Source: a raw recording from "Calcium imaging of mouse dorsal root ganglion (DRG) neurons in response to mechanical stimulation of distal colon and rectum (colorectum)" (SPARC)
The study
The authors harvest mouse colorectum, spinal nerves and T12 to S1 DRGs, still connected, in 32-34°C Krebs solution. They stimulate the colorectum mechanically (distension, mucosal shear), then with chemicals, and image whole ganglia to find which neurons respond and where they lie.

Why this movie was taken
It is one of many recordings, not chosen for what it shows. It films the S1 DRG of a 16-week-old female, zymosan group (not explained further), in widefield. VGLUT2 sensory neurons express GCaMP6f (brighter when calcium rises); only a small share of them serve the colon. The stimulus, read from the file name, is fluid flow along the colorectal lining; onset times are not recorded. Top: fluorescence as deposited, reduced in size. Bottom: same field, aligned, showing each spot's rise over baseline relative to its surroundings (black none, white 4%), lightly smoothed; it hides field-wide changes, and focus shifts, movement or debris can light it up. Rings or crescents there when tissue shifts are probably dust. 175 frames, about 35 s (timed from this mouse's other recordings), one in 12 kept, so brief events can be missed. Scale not recorded.

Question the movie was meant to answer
Do any neurons in this ganglion change calcium during the recording with mucosal shear, and if so, which, where and when?

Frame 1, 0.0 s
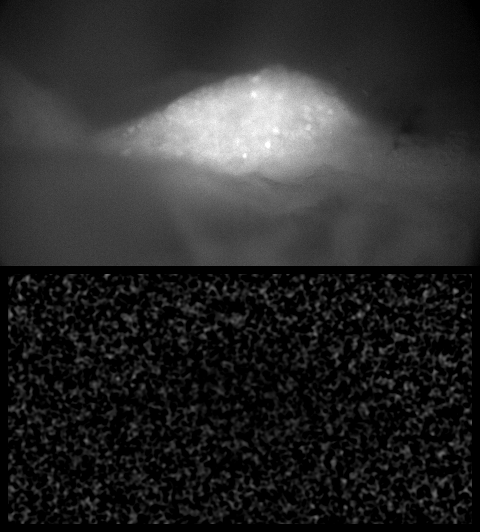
The S1 dorsal root ganglion holds the cell bodies of sensory neurons, packed into a swelling that tapers toward its nerve and root. Each neuron has one axon that splits, with one branch running to the periphery and the other to the spinal cord. In mice, colorectal afferents reach the S1 ganglion mainly through the pelvic nerve, and their endings in the gut wall include mucosal ones that respond to light stroking. Fluid shear should deform such endings, open mechanosensitive channels and trigger spikes. When these spikes invade the soma, voltage-gated calcium channels open and GCaMP6f brightens within a fraction of a second. Only a few cells should respond, because most S1 neurons serve other tissues. In other work, intracolonic zymosan sensitizes colorectal afferents, but one recording cannot test that here.

At the start the ganglion appears to be at rest. A handful of somata stand out against the diffuse glow of out-of-focus neurons and fibres, but their steady brightness could reflect strong GCaMP6f expression, raised resting calcium or simply a superficial position. The map of rise over baseline shows only fine speckle, inside and outside the ganglion alike, with no soma-sized focus, so no neuron is detectably above its baseline yet.

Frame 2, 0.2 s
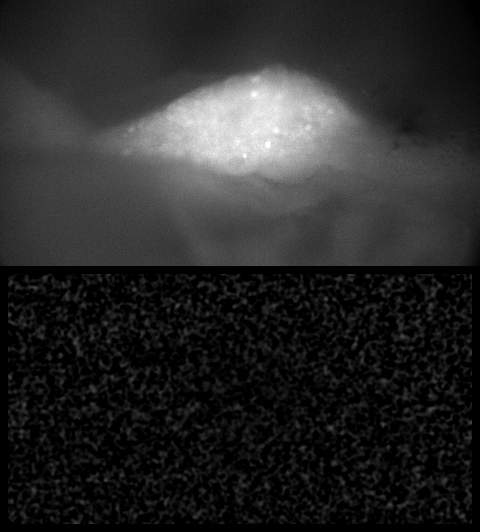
The S1 neurons remain quiet over this fifth of a second: no soma is convincingly above its baseline, and the few bright cell bodies keep their places. Fluorescence falls by about 1.6% over ganglion and surrounding tissue alike, so this is lamp settling or rapid early bleaching rather than neurons losing calcium. The speckle in the rise map also becomes fainter everywhere, as noise would.

The ganglion does not measurably move between these frames, which makes a real change in one cell easier to trust. A faint spot is just emerging at the ganglion's lower margin, beside the fold, but it barely exceeds the speckle.

GCaMP6f is fast enough to report a burst of spikes within this interval, so a strong somatic response should have begun to show. Its absence fits flow that has not yet started, or endings that shear has not yet brought to threshold. A single spike, or firing in a deep neuron, could still be lost in the out-of-focus glow.

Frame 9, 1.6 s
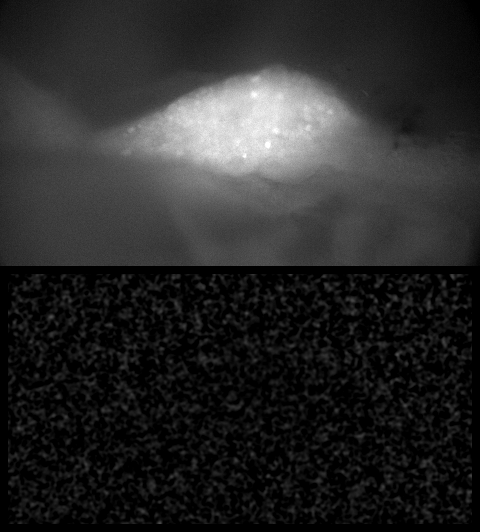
The S1 ganglion stays quiet through 1.6 s apart from one weak, local change at its lower margin. A small spot beside the fold peaks at about 0.4 s, some 2% above its surroundings, and sinks toward the speckle over the next second. The ganglion is still during this time, so displacement of a bright edge does not readily explain it. A quick rise and slower fall is the course GCaMP6f follows after one or a few spikes, so a dim neuron at the margin is possible; its place at the very edge, beside the fold, also leaves drifting debris open.

No bright soma changes. GCaMP6f takes longer to decay than to rise, so a superficial cell that had fired a strong burst should stay visibly brighter across several of these frames. The steady bright somata therefore probably differ from their neighbours in indicator level, resting calcium or depth rather than in ongoing burst firing. Because flow onset is unknown, this may be a pre-stimulus baseline.

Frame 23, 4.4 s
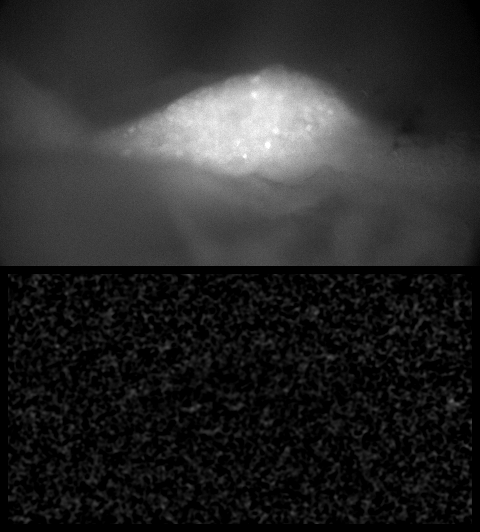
One S1 neuron probably fires at about 3 s. A small round spot just below the brightest lower-middle soma rises within about half a second, peaks at 3.0 to 3.2 s and fades by about 4.0 s. It is about as wide as the small bright soma near the lower margin, so it could be a dim cell body in its own right, and it is separated from the bright soma, which does not change with it. The ganglion holds still, so a shifting edge is unlikely. In this same kind of preparation GCaMP6f resolves single action potentials in ganglion neurons (PMC6513768), so one or a few spikes would be enough.

The spot at the lower margin, beside the fold, brightens again at 3.4 to 3.8 s, by about 2.5%, and falls back by about 4.0 s. Recurrence in one place with a fast rise makes a second sparsely active neuron possible, but its marginal position makes it less secure.

Neither event can be tied to shear, because nothing yet shows that flow has started. The faint spot at 4.2 to 4.6 s lies outside the cell-body swelling and is not a soma.

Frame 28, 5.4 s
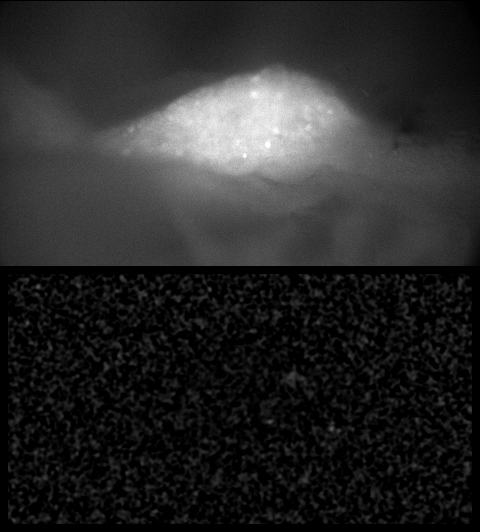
The dim neuron below the brightest lower-middle soma probably fires again: its small round spot strengthens from about 4.8 s and peaks at 5.2 s. The spot at the lower margin also rises from 5.2 s and is still strengthening at 5.4 s.

Then, between 5.2 and 5.4 s, the whole ganglion jolts sideways by a fraction of a soma, and tissue brightness changes slightly across the field. A mechanical disturbance like this could be the start of flow through the colorectum, which would tug on the connected nerves, but the onset is not recorded, so this is a guess.

The jolt changes how the other sign should be read. At 5.4 s a faint, diffuse patch lights up among the cell bodies between the central bright somata and the blunt-end cluster. It is absent at 5.2 s and broader than a sharp soma, as a deep neuron would look, but because it appears with the jolt, displacement is the likelier source. A neuron that had really filled with calcium should fade gradually after the movement.

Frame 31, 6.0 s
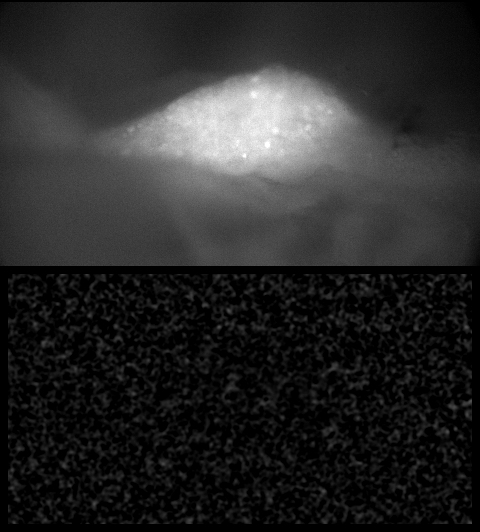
The S1 neurons do not develop the diffuse patch into a calcium response. It is present at 5.4 and 5.6 s and has sunk into the speckle by 5.8 s, which is too abrupt for a soma clearing a real calcium load and fits the jolt of the ganglion that brought it.

The spot below the brightest lower-middle soma fades more gradually, over about a second from its 5.2 s peak, as GCaMP6f would after a brief discharge. The spot at the lower margin peaks at 5.6 s and is weakening by 6.0 s. Both had begun to rise before the jolt, so movement does not account for their onset, although it may have shaped what followed.

The ganglion was nearly still until about 5.2 s and has become unsteady. Another shear recording of this ganglion becomes unsteady at almost the same time, so flow has probably just started. If so, it has not recruited a bright, superficial soma in its first half second or so.

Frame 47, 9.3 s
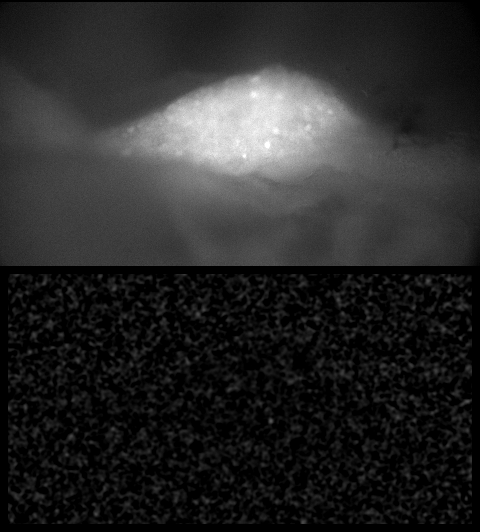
The dim neuron below the brightest lower-middle soma is probably firing again, now twice within about a second. Its spot brightens weakly at 7.8 to 8.0 s, dips, then rises to its strongest yet at 8.9 to 9.1 s, about 2.5% above its surroundings, and is already fading at 9.3 s. The rise takes 0.4 s or less and the fall is slower, which is what spike-driven calcium entry followed by pumping and buffering would give with GCaMP6f.

The ganglion holds still around the second and stronger rise, and the bright soma just above does not change with it, so a displaced edge is an unlikely cause. The spot is compact and round, the size of a small cell body, with no dark partner on the opposite side as a shifted edge would leave.

No other soma shows the same course. Firing had been visible before the tissue became unsteady, so these events need not be a response to flow. They look like sparse, irregular activity, probably one or a few spikes each time.

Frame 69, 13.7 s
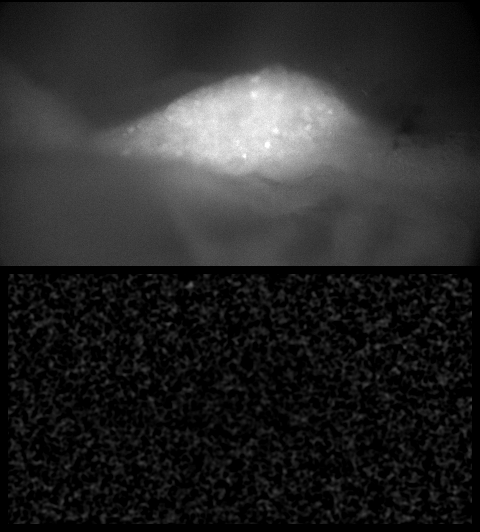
The same dim neuron gives its clearest transient of this stretch. Its spot fades after 9.3 s and is near baseline by about 10.5 s, then rises within about half a second to a new peak at 11.1 s and decays over the next second or so, reaching baseline by about 12.9 s. What is visible at 11.5 s is the falling phase.

The ganglion does not jump between about 10.1 and 13.1 s, so this transient occurred in still tissue and cannot easily be the edge of the brighter soma moving. The soma above it stays steady, as do the other bright cells. A fast rise, slow fall and recurrence at one soma-sized spot together favour a neuron that fires one or a few spikes at irregular intervals. The alternatives are a process or cell fragment in the same place with its own calcium changes.

If flow is on, it is not driving this cell steadily: the spot is silent again through 13.7 s. The faint speck at 13.7 s lies well outside the ganglion.

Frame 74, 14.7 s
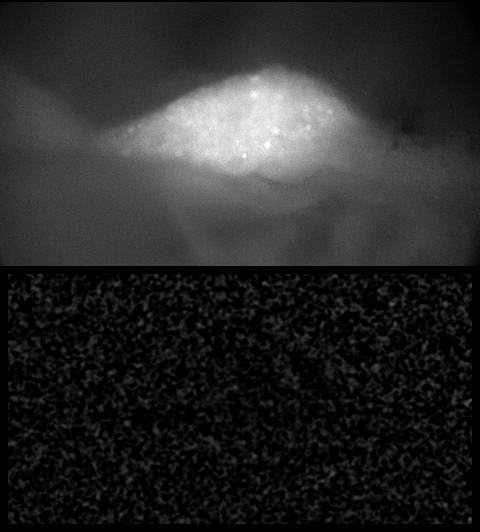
The S1 neurons are quiet through 14.7 s. The dim cell below the brightest lower-middle soma stays at baseline, so its earlier activity has not become sustained firing. The bright somata hold their places and brightness apart from small sideways jumps shared by the whole ganglion.

The rise map shows only faint, ill-defined smudges among the blunt-end cells at 14.5 to 14.7 s, no stronger than speckle outside the ganglion and without a soma's outline.

A mucosal afferent is usually silent at rest and answers light stroking with a brief burst (PMC6288476), so if flow is on, a shear-driven cell could have fired early and fallen silent. None was seen to do so clearly, and any such input at this stage is absent or too weak, sparse or deep to detect here.

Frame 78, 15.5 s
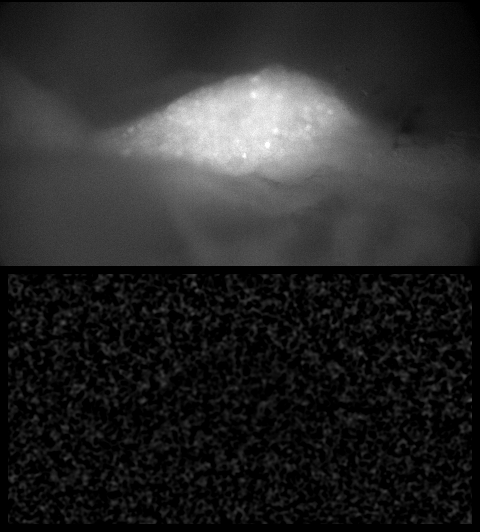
The S1 neurons show no calcium response through 15.5 s. The dim cell below the brightest lower-middle soma remains silent, and no bright soma rises or decays individually. The ganglion as a whole makes small sideways jumps from about 15.3 s.

A pinpoint rise near the blunt-end margin, just below the cell cluster, appears at 14.9 to 15.1 s and is lost by 15.3 s. It is barely above the speckle and, unlike the spot below the bright soma, has no slower fall or earlier history at the same place, so it does not establish firing. A faint smudge near the outermost blunt-end soma, present at 14.7 s, is visible again at 15.5 s without growing. A weak response there cannot be excluded, but noise or motion of that bright cell would look the same.

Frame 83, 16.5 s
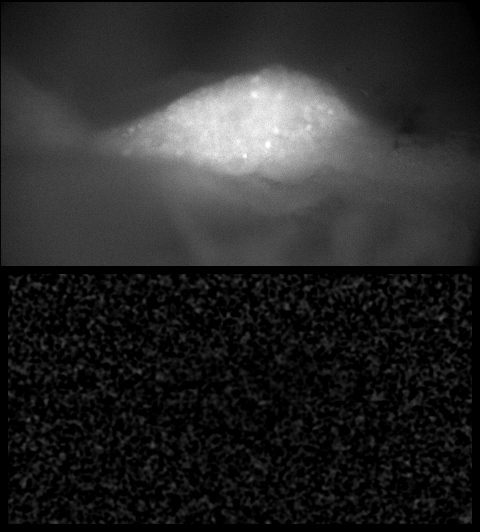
The S1 neurons show no calcium response through 16.5 s. The faint smudge near the outermost blunt-end soma does not persist beyond 15.5 s or grow into a soma-sized focus, so it gives no support for a firing neuron there. Another weak smudge among the blunt-end cells at 16.1 s is gone by 16.3 s, too brief and too faint to separate from noise. The dim cell below the brightest lower-middle soma has now been silent for more than three seconds.

The bright somata keep their arrangement and move together by tiny steps, as expected if the whole ganglion is being tugged. The speckle is fainter over the ganglion than over the surrounding tissue, so a strong rise in a superficial soma should stand out. Its absence argues against strong burst firing near the surface, although the glow of neighbouring neurons could still dilute a weak or deep response.

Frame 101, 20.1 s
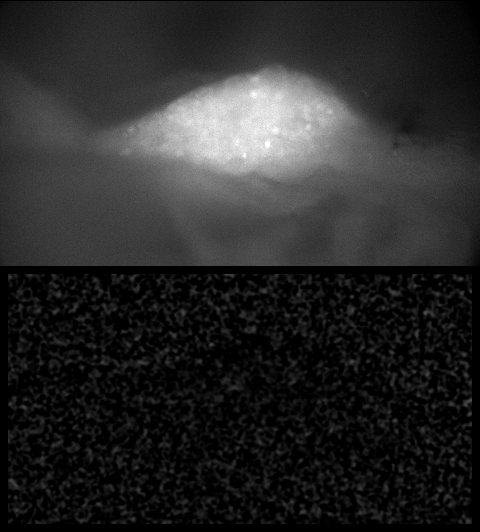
After several quiet seconds the dim neuron below the brightest lower-middle soma probably fires once more. Its spot rises at 17.5 s, somewhat more weakly than at 9 and 11 s, and is gone by about 18.3 s. The ganglion does not jump between 16.9 and 18.3 s, so this is again hard to blame on movement. A single isolated transient after a gap of about six seconds fits irregular, low-rate firing rather than a cell held above threshold by flow.

The spot at the lower margin brightens briefly at 16.7 s and again from about 19.3 s to 20.1 s. The ganglion jumps at 16.5 to 16.9 s and again around 19 to 20 s, and the second rise is slow, so movement competes strongly there.

At 20.1 s a very faint haze among the central cell bodies is no stronger than the speckle over surrounding tissue, and part of the ganglion's upper edge reads below baseline; displacement explains both better than calcium entry into one neuron.

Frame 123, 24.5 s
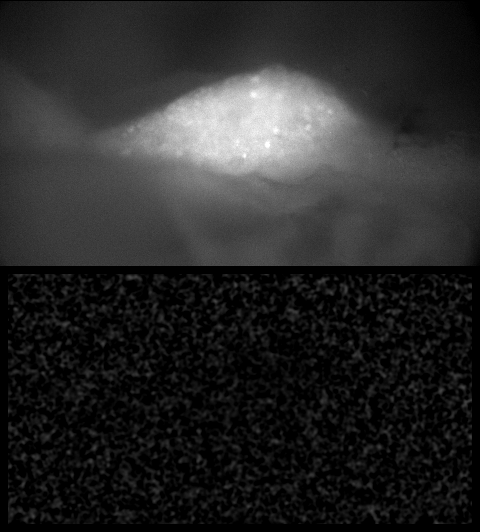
The S1 neurons are quiet between 20.1 and 24.5 s. The dim cell below the brightest lower-middle soma shows only a weak rise at about 20.9 s, too small to count with confidence, and the lower-margin spot returns to baseline by about 21.3 s. The central haze seen at 20.1 s does not build into a soma-sized focus, so it gives no support for a deep neuron starting to fire.

A faint spot at 21.5 s lies beyond the blunt end, outside the cell-body swelling and beside the dark gap in the adjoining tissue. It is gone by 22.3 s, so noise or movement there explains it better than a neuron.

Any burst strong enough to load a superficial soma should have left a decaying signal in at least one sample, though one or two spikes could have fallen between them. The ganglion still makes small side-to-side jumps, which suggests that flow is still on; if so, its drive to visible somata is subthreshold or very sparse.

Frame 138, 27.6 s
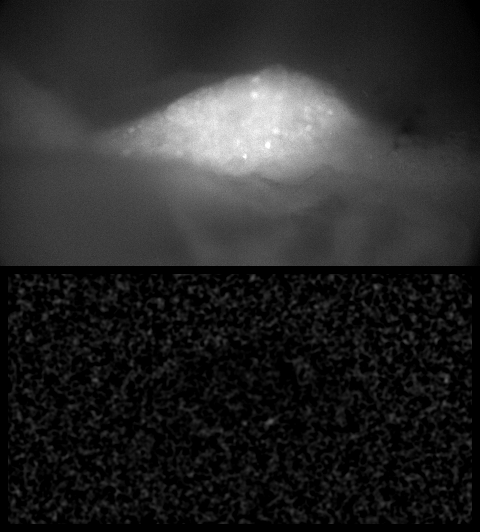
The dim neuron below the brightest lower-middle soma probably gives a weak transient at about 25.1 to 25.5 s and then brightens strongly at 27.6 s, to about 2.5% above its surroundings. The second rise takes 0.4 s or less, fast enough for spike-driven calcium entry.

This time, though, the whole ganglion jolts between 27.4 and 27.6 s. The small soma near the lower margin brightens slightly too, and marks appear near other cell edges. The rise is at the place where transients occurred in still tissue, so a discharge remains plausible, but displacement could produce or enlarge it.

The jolt ends the side-to-side unsteadiness that has lasted since about 5.3 s. If that unsteadiness marks flow, flow has probably just stopped, and across its 22 s no S1 soma switched into clear, sustained firing.

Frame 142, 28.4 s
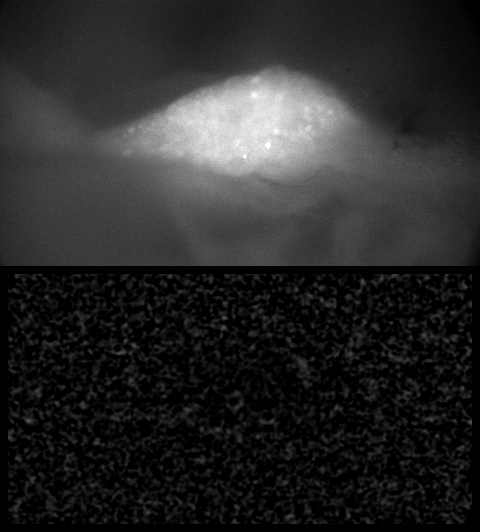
The spot below the brightest lower-middle soma stays strong at 27.8 and 28.0 s, weakens at 28.2 s and keeps falling at 28.4 s. That decline over about a second resembles the earlier transients, so a discharge of the same dim neuron remains plausible. Because it began with a jolt of the whole ganglion, it is weaker evidence than the transients seen in still tissue.

At 28.4 s faint rings with dark centres appear in the rise map, one around the brightest lower-middle soma and others in the tapered half. Their similar size, and their appearance just after the ganglion has shifted, point to dust in the light path rather than to calcium, which should fill a cell body.

A broad, weak patch near the upper blunt-end somata is visible at 27.8 s, fainter at 28.0 s and visible again at 28.4 s. It lies somewhat closer to the blunt end than the patch at 5.4 s. A deep neuron firing sparsely is possible, but both patches appear with a jolt, which favours movement.

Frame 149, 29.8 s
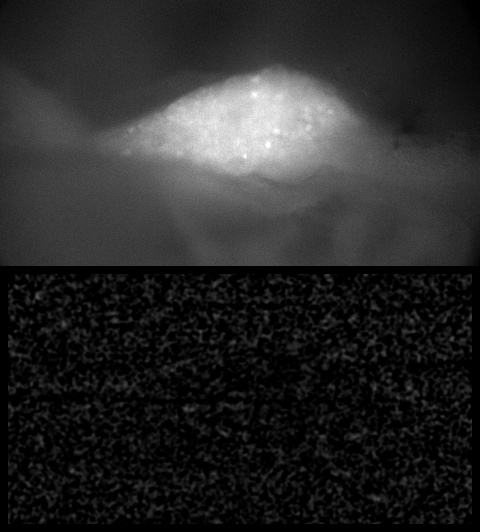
The S1 neurons give no convincing calcium response from 28.4 to 29.8 s. The dim cell below the brightest lower-middle soma falls back toward the speckle without a new rise.

The broad patch near the upper blunt-end somata holds its place through 28.8 s, weakens at 29.0 s and is gone by 29.4 s. It stays barely above the speckle and has no soma outline, so slow displacement explains it as well as a deep neuron would.

In the tapered half, a mark that was already faint at 28.0 to 28.4 s becomes clearer by 29.2 to 29.4 s. It is a curved crescent rather than a filled soma, and a similar crescent lies beside it toward the lower middle. Two neurons would not be expected to light only their lower rims together, so these are probably dust outlines exposed by the shift of the ganglion at 27.6 s. A faint streak along the ganglion's upper edge at the same time also fits movement.

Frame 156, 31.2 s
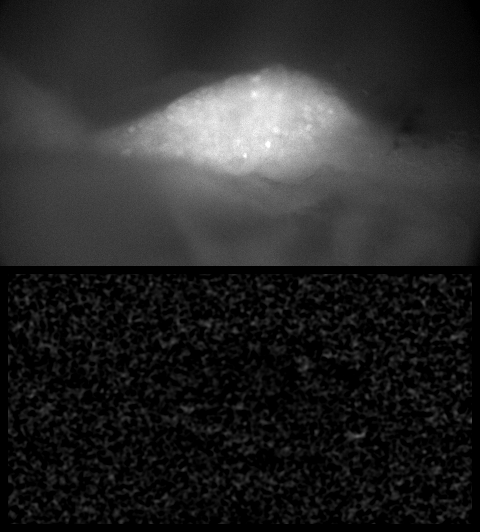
The S1 neurons still show no new calcium response, and the marks visible from 29.8 to 31.2 s are mostly not neuronal. In the lower middle a curved mark is clear at 30.0 to 30.2 s, and the crescent in the tapered half holds its place weakly throughout. Calcium filling a cell body should light a rounded soma, so these paired arcs are better read as dust outlines in tissue that has shifted.

Among the upper blunt-end somata, a weak patch is present from about 30.0 to 31.2 s, at nearly the place where one appeared at 28.4 s. It could be a deep neuron, but it is diffuse and has no sharp rise followed by a slower fall.

The clearest mark, a crescent from 30.8 s onward, lies in tissue beneath the blunt end, outside the cell-body swelling. It appears as the ganglion jumps slightly at 30.6 to 31.0 s and is probably dust, not a sensory neuron. The dim cell below the brightest lower-middle soma shows no clear transient.

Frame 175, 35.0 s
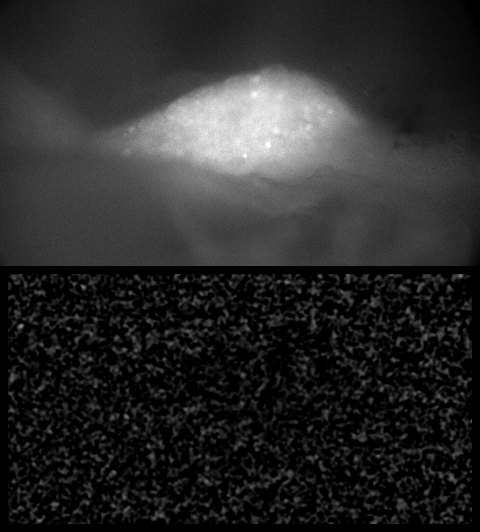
The S1 neurons end the recording without a new convincing transient. The dim cell below the brightest lower-middle soma stays only slightly above its quiet level, without the sharp rises it showed earlier; the ring of dust around its bright neighbour now overlaps it, so small changes there cannot be trusted.

The mark in the tapered half persists to at least 34.6 s, longer than a single discharge would hold GCaMP6f up. It keeps the curved form of a dust outline and never fills a soma, and faint streaks run through it and beyond the ganglion, so sustained firing is unlikely. A second mark in the lower middle, clearest at 31.8 to 32.4 s, has the same curved form. At 35.0 s coarser speckle across the whole field would hide any of these.

Fluorescence has declined slowly by about 1 to 2% over ganglion and surrounding tissue together, as bleaching would do. No neuron shows a change that begins with the tissue disturbance thought to mark flow and lasts through it, so none can be called shear-responsive, although sparse or deep firing could be missed.

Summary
The S1 ganglion houses sensory neuron somata whose peripheral branches can reach the colorectum. When spikes invade a soma, calcium enters and GCaMP6f brightens quickly, then fades more slowly. One small, dim source, just below the brightest lower-middle soma, probably did this repeatedly: at about 3.1, 5.2, 8.0, 9.0, 11.1, 17.5, 25.2 and 27.6 s. The rises at 3.1, 9.0, 11.1 and 17.5 s came while the ganglion was still; they took about half a second or less, reached about 1.5 to 2.5% over the surroundings and faded over roughly a second. The source is round and about as wide as a small soma, so it is probably a neuron firing one or a few spikes at a time. A second spot at the lower margin brightened at about 0.4, 3.5, 5.5 and 16.7 s, less securely. The ganglion jolted at about 5.3 s, was unsteady until 27.5 s, then jolted again. The other bright somata kept steady calcium signals, and the rings and crescents after 27.6 s are probably dust.

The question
Yes, probably one neuron changes calcium, at the times above, but nothing ties it to shear. The unsteadiness from 5.3 to 27.5 s probably marks the flow, because another shear recording of this ganglion becomes unsteady over nearly the same span; that timing is inferred, not recorded. The neuron was active once or twice before this period and about five times during its 22 s, so its rate did not rise. The same place also brightens intermittently in a distension recording of this field, including before that recording becomes unsteady. This looks like ongoing, irregular activity. Mucosal afferents are usually silent at rest and burst when the mucosa is stroked (PMC6288476), which this cell does not resemble. No soma fired strongly or steadily during the presumed flow. That is unsurprising, since only 8.3% of colorectal afferents recorded in a similar study lay in S1 (PMC6513768). Deep neurons, single spikes and events between samples could have been missed.

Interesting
1. A dim S1 neuron probably fires sparsely at about 0.2 transients per second, whatever the stimulus. Confidence is moderate: the signal is small, and the 5.2 and 27.6 s events lie close to jolts. In this type of preparation GCaMP6f resolves individual action potentials (PMC6513768), so the full-rate recording could show whether each transient is one spike. Nerve block, or cutting the colorectal branch, would tell whether the spikes start in the gut, elsewhere or in the ganglion.

2. The lower-margin spot may be a second sparsely active neuron. Confidence is low, because it lies beside the fold and some of its rises coincide with movement. Focal imaging of that margin would settle it.

3. Ongoing firing in a zymosan-group ganglion could reflect sensitization, but one cell in one mouse cannot show this, and the cell may not serve the colon. Longer unstimulated recordings in zymosan and saline mice, with retrograde labelling from the colorectum, would test it.

4. A few somata stay much brighter than their neighbours throughout. Indicator level, resting calcium or depth could explain this; calcium-lifetime imaging and staining for GCaMP would separate them.

